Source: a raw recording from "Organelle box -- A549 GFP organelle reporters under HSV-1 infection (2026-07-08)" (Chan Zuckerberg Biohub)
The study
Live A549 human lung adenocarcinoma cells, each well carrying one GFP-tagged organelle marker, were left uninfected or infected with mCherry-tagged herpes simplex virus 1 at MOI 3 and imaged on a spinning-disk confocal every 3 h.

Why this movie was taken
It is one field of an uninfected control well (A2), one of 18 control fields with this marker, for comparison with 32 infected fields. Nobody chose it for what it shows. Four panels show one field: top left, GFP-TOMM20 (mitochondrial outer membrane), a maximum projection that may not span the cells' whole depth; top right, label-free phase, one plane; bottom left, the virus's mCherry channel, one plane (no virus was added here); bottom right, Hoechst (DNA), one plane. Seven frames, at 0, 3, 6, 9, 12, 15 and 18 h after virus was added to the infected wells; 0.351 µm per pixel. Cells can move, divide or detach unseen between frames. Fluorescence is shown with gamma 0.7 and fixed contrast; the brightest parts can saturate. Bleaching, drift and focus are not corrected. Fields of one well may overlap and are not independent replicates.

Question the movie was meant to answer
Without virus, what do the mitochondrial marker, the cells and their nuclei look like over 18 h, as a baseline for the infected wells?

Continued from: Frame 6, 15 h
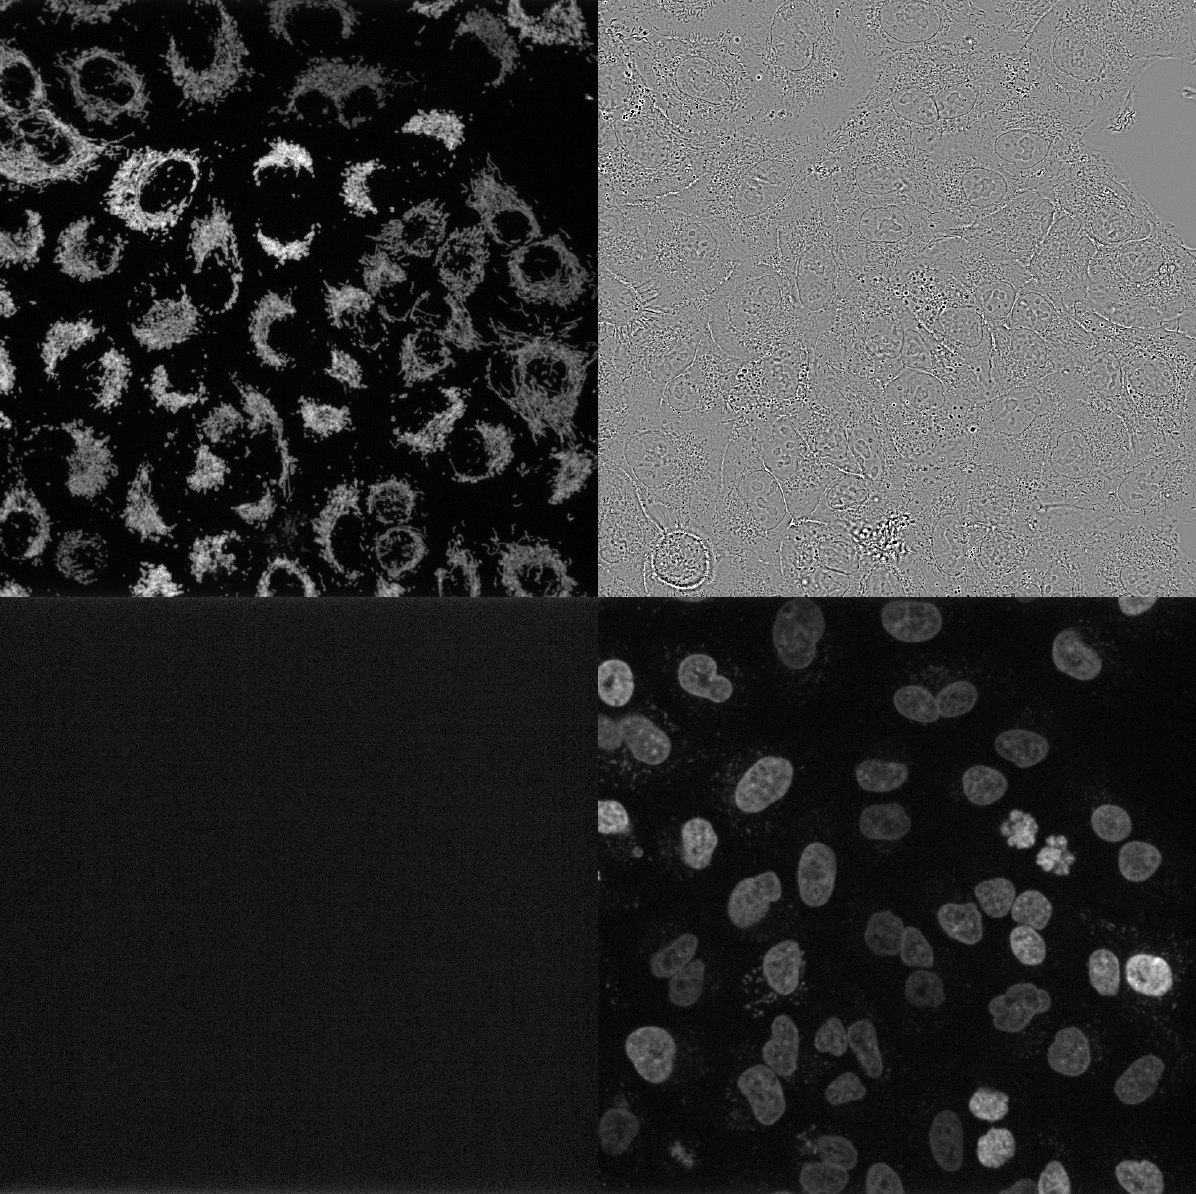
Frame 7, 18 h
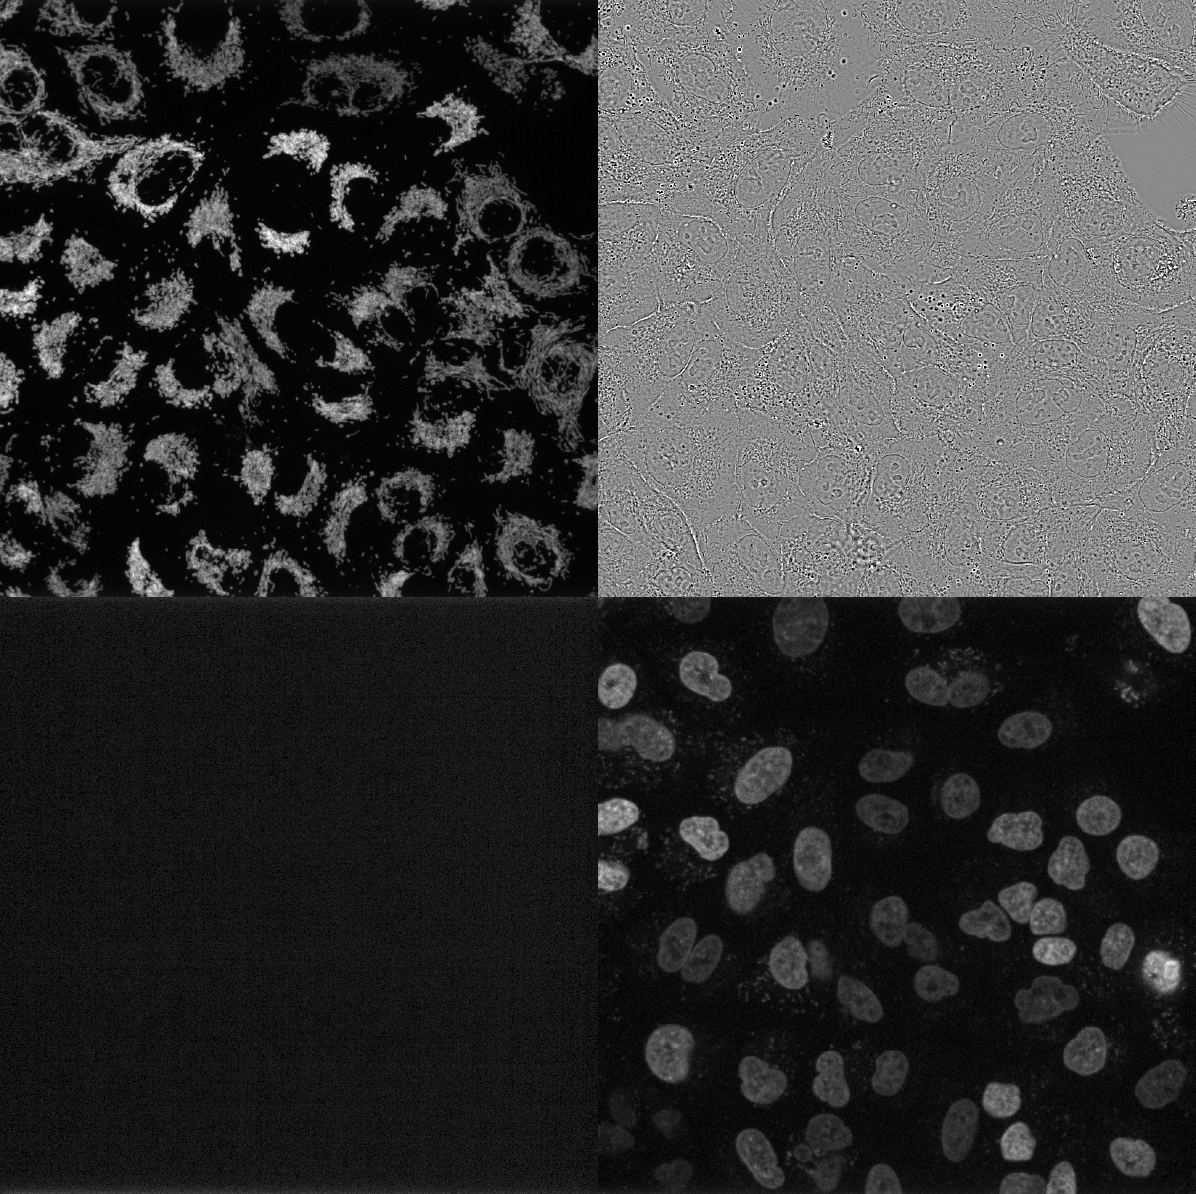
The culture ends the series denser and nearly closed, with newly divided cells settling into interphase. The two telophase-like rosettes of 15 h have relaxed into uneven but decondensed nuclei, which supports the reading that they were exiting mitosis. Their mitochondria have moved from around the chromatin to opposite outer sides, as in the earlier pair, whose caps persist. In other human cells, mitochondria ride growing microtubule tips away from the division plane at cytokinesis (PMC4538849), so such transport is a plausible cause, though no microtubules are labelled here. The pattern is not universal: a third pair, divided by 15 h in the lower sheet, has horseshoes that are not mirror images.

The rounded cell at lower left has flattened and probably divided: two mitochondrial clusters lie there near dim, out-of-plane nuclei. Beside the shrinking upper-right gap, a dim-TOMM20 cell has probably entered mitosis: its smooth nucleus has given way to clumps of bright DNA, its mitochondria are short and dispersed, and its body has drawn in, leaving retraction fibres like those of the cell that rounded at 9 h. Death is less likely but not excluded.

Caps, rings and threads coexist without field-wide fragmentation or mCherry signal. Infected wells should therefore be compared with a crowded, dividing baseline, in which one-sided mitochondrial caps are common.

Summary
This uninfected A549 culture mainly proliferated. Nuclei in view rose from roughly 35 at 0 h to 60 at 18 h, including partial nuclei at the edges. That equals a doubling in about 23 h if migration is ignored; division probably contributed most. Bare substrate shrank from about 26% to 1% of the field: the open lower edge was covered by 15 h, and by 18 h only a small gap remained at upper right. Cells also moved: one nucleus probably travelled about 105 µm between 3 and 12 h before dividing.

Mitochondria followed the cell cycle. Interphase cells kept threads, rings or one-sided crescents, which changed within 3 h. Mitotic cells drew in and held short, scattered pieces (0, 9, 15 and probably 18 h). A probable prophase nucleus at 12 h still had filamentous mitochondria, suggesting that condensation begins before fragmentation. Daughters rebuilt networks around condensed or irregular chromatin, and two pairs then shifted them to outer caps (12 to 15 h and 15 to 18 h). Microtubule-based transport is the likely cause, but was not labelled. Most divisions fell between frames, so parentage is inferred from position, nuclear size, DNA signal and TOMM20 brightness.

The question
This field answers the question partly. Without virus, mitochondria range from threads to dense caps, mostly near nuclei, with no field-wide fragmentation by eye (0 to 18 h). Most nuclei are smooth ovals with nucleoli, but lobed and budded ones occur throughout, and some such cells still enter mitosis. Cells spread and divide, and death is at most rare: a granular cluster at 15 h is uncertain, and a cell with clumped DNA at 18 h is more probably mitotic. The mCherry channel stays free of cell-shaped signal; by the same measure, one infected field of the dataset shows it from 6 h. Two other control fields, one in another well, also grew (about 35 to 59 and 46 to 74 nuclei).

These few fields cannot give frequencies. TOMM20 reports neither membrane potential nor respiration, and uncorrected bleaching prevents reading brightness as protein level. Infected fields should be matched for density and mitosis.

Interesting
1. The cell with clustered small nuclear bodies (0 h) probably divided by 6 h into two separate-looking cells, but from 12 h the two nuclei touch beside one apparently continuous, dim TOMM20 mass. Regressed cytokinesis could leave a binucleate cell. However, a phase-dark line runs between the nuclei, and at 18 h another lies in line with it below them, which favours two closely apposed sisters. Minute-scale imaging with membrane and histone markers would decide.

2. Sister cells moved mitochondria from around the nucleus to mirror-image outer caps within 3 h in two pairs, but not in a third (15 to 18 h). This could reflect transport on growing microtubule tips, known at cytokinesis (PMC4538849), or centrosome position in early G1. The pattern is fairly clear, the cause speculative. Centrin and tubulin imaging, with nocodazole, or Miro or Cenp-F depletion, would test it.

3. Faint Hoechst specks outside nuclei increased from about 40 at 0 h to 260 at 18 h, over cells and not on bare substrate. They also rose in two other control fields but not in one infected field. Some of the rise follows the greater cell cover. They could be dye in lysosomes, mitochondrial nucleoids, DNA debris or mycoplasma; their identity is unknown. TFAM and LAMP1 co-staining and mycoplasma PCR would distinguish these.

